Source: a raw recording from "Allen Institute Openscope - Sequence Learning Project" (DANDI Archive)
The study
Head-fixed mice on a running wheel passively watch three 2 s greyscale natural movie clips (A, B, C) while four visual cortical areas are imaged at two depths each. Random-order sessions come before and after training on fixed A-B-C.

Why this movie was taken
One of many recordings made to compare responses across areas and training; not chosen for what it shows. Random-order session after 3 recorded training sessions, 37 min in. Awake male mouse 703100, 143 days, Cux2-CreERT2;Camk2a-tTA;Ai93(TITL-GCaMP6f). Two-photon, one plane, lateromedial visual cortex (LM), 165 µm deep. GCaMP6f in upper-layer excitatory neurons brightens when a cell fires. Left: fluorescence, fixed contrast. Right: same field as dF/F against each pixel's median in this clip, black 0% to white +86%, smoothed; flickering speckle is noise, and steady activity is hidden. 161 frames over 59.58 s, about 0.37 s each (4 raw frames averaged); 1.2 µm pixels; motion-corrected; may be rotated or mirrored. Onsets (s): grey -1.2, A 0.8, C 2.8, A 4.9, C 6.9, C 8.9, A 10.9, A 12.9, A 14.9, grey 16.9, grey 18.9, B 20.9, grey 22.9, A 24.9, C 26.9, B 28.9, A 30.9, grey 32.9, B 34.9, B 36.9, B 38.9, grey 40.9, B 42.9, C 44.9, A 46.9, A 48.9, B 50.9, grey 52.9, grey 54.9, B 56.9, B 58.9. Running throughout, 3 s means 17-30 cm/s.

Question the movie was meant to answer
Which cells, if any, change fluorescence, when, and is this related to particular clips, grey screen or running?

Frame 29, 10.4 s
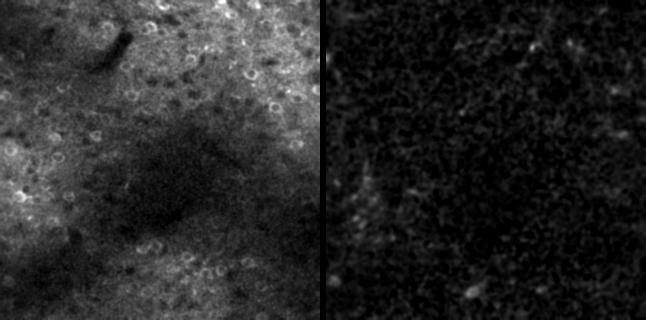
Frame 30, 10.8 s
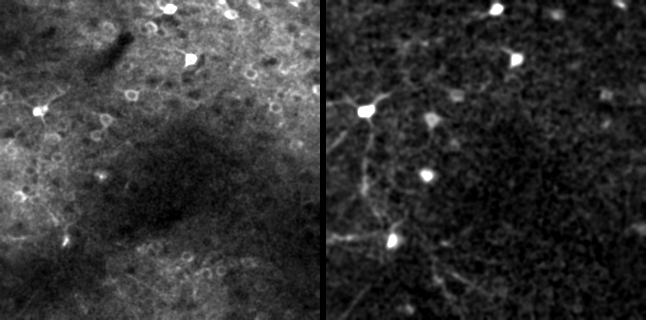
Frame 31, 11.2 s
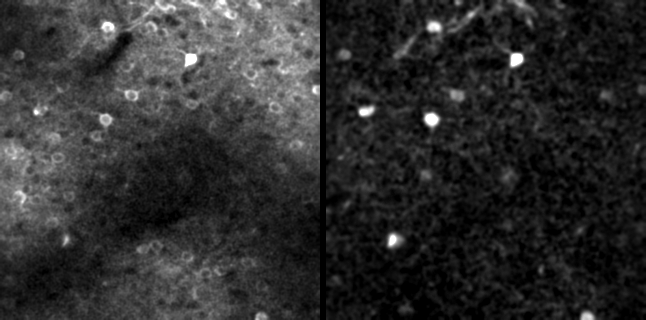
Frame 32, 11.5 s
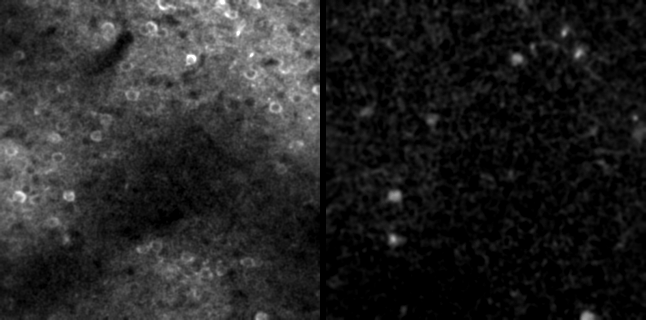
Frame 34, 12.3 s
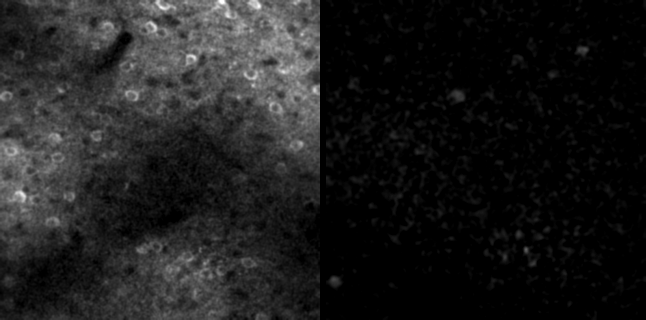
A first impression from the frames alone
One-second synchronous event that changes its membership from frame to frame. Seen: about 35 structures, including somata with dendrites, light together at 10.8 s with neuropil about 16% up. At 11.2 s the left triangular soma and lower-left dendrites shrink, while a ring cell near the dark streak, one left of the dark zone and oblique upper dendrites become bright. By 11.5 s most are gone. Haze had already begun to rise at 10.4 s. It is the only such event in 60 s and falls at the end of the only back-to-back C pair. Known: brief abnormal synchrony occurs in some Ai93 mice. Inference: a rare population burst, possibly spreading across the plane or growing out of the late-C response, or a brief tissue displacement. The triangular soma, which has no clear resting outline, keeps displacement possible.

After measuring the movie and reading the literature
One oversized burst as clip C ended
Once in a minute, as a repeated film clip ended, two nerve cells that usually respond then were joined by many structures in the mouse's visual cortex that usually do not, in a brief burst that was real cell activity rather than tissue movement but whose cause is not settled.

What could not be tested comes first: there is one event in one minute, and no raw 11 Hz frames, simultaneous planes, pupil, LFP or z-stack. Cause is therefore inferred.

Upper-layer neurons in this plane fire sparsely: a typical frame has two patches above 30% dF/F. At 10.8 s there are 30, and the background between cells rises 10.7%, the largest excursion of the minute. It begins at 10.4 s, is field-wide but stronger left and top, and is over by 11.9 s. The first reader saw this correctly; the numbers are slightly lower.

It is calcium, not movement. The plane shifts by 0.1 px, quiet cells keep their pattern and no pixels darken strongly. Recruited ring cells have the same outline before and after; the triangular cell has a faint resting process at its place; decay matches 55 other transients.

The end of clip C, rather than the C-C pair, is the better lead. Two ROIs respond reliably late in C, one at all five ends, and both are at their largest here. The event map resembles all four other C ends more than any other window. Masking those two cells weakens but keeps this; masking the whole lower-left quadrant leaves it above control on only two of four. In the same mouse's LM four days earlier the end of C raises the background about 2% over ten repeats; in this movie without the event the rise is not significant. No burst follows C-C pairs in three other mice. Chance timing is about 7%, and 20 of 29 event ROIs never exceed 0.2 at another C end; 14 are silent all the rest of the minute.

The change in membership is real and partly ordinary: early cells decay normally, clip A starts at 10.9 s and brings its own cells, and four further ROIs peak one frame later. No wave is resolved. Averaging four raw frames could merge successive firing but not create the event.

I favour an amplified, widened late-C response set by a momentary shared gain change (about 60%). Precisely timed movie episodes with variable gain are known in mouse V1 (PMC8397750). An interictal-like event, known in 1 of 7 mice of this genotype (PMC5604087), and a chance spontaneous or arousal burst remain at about 18% each. One strong A cell responded weakly afterwards and the field dipped to a level otherwise seen only in grey, which favours the interictal reading; three other A-cell ROIs were not clearly reduced. No paper on the dataset was found. This is a modest new case of known variability.

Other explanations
1. Interictal-like event of Ai93 mice, about 18%. For: genotype (1/7 Cux2;Camk2a;Ai93 mice, PMC5604087); field-wide rise; 20 of 29 ROIs unrelated to C; strong A cell ROI 44 then gave its weakest of 9 responses (0.44 against 0.97-1.39); field later dipped to -3.2%, a level otherwise reached only during grey. Against: once per minute (published 0.1-0.5 Hz); recruitment over two frames; 3 other A-cell ROIs were not clearly reduced; such events are usually absent or small in visual cortex. 0.37 s frames cannot exclude it.
2. Spontaneous or arousal/movement burst meeting the C end by chance, about 18%. For: many one-off cells; 6.8% chance timing. Against: both reliable late-C cells were at their maximum. Running (19, 18, then 30 cm/s in 3 s bins) is too coarse to test.
3. Specific effect of a C-C pair, about 2%: 1 of 1 here, none in three other mice and areas (weak test).
4. Tissue displacement, about 1%: 0.1 px shift, stable quiet cells, no negative pixels, same resting outlines, normal decay. Ring contrast fell 0.246 to 0.213, read as added neuropil light. Depth was tested only indirectly; the positive control was lateral.
5. Laser or display gain, <1%: cell-specific; vessel +2% against tissue +5% in frame 29 (vessel frame noise SD 23 units, so weak alone).
AVERAGING: four raw frames per shown frame could merge non-simultaneous firing within 0.37 s and hide order, but could not create the field-wide rise. A 60 s excerpt makes 'only event' and 'one-off' cells hold for this minute only.

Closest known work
Nearest opened: PMC8397750 (passages read): mouse V1 L2/3 responses to repeated movie clips are sparse, precisely timed episodes of variable gain, and some trials have high population amplitude. Same: a fixed-time episode of variable size. Differs: V1, GCaMP6s; no single-burst description with one-off cells in what I read.
PMC5604087 (passages read): large brief events in Ai93 lines, 1/7 Cux2;Camk2a;Ai93 mice, visible as a two-photon field mean. Same: genotype, field-wide rise. Differs: recurrent at 0.1-0.5 Hz, stereotyped, mainly antero-lateral.
Abstract only: PMC6510533 (ongoing bilateral fluctuations explain response variability, widefield), PMC4534383 (shared gain and offset variability); PMC10849505 (sequence learning in V1 L2/3; here the event starts before C ends).
Left as new: only the single LM example with its one-off and next-frame cells.

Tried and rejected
Displacement and gain change. Travelling wave: not resolved. C-C pair as cause: no burst at pairs elsewhere. General suppression of the next A response: one cell only. Late-C neuropil rise in this movie without the event: not significant. Broad late-C identity of the event: weakened when the lower-left quadrant is masked. Late-C maps in same-mouse V1 correlate 0.12-0.41 against a random-window median 0.06, suggestive only.

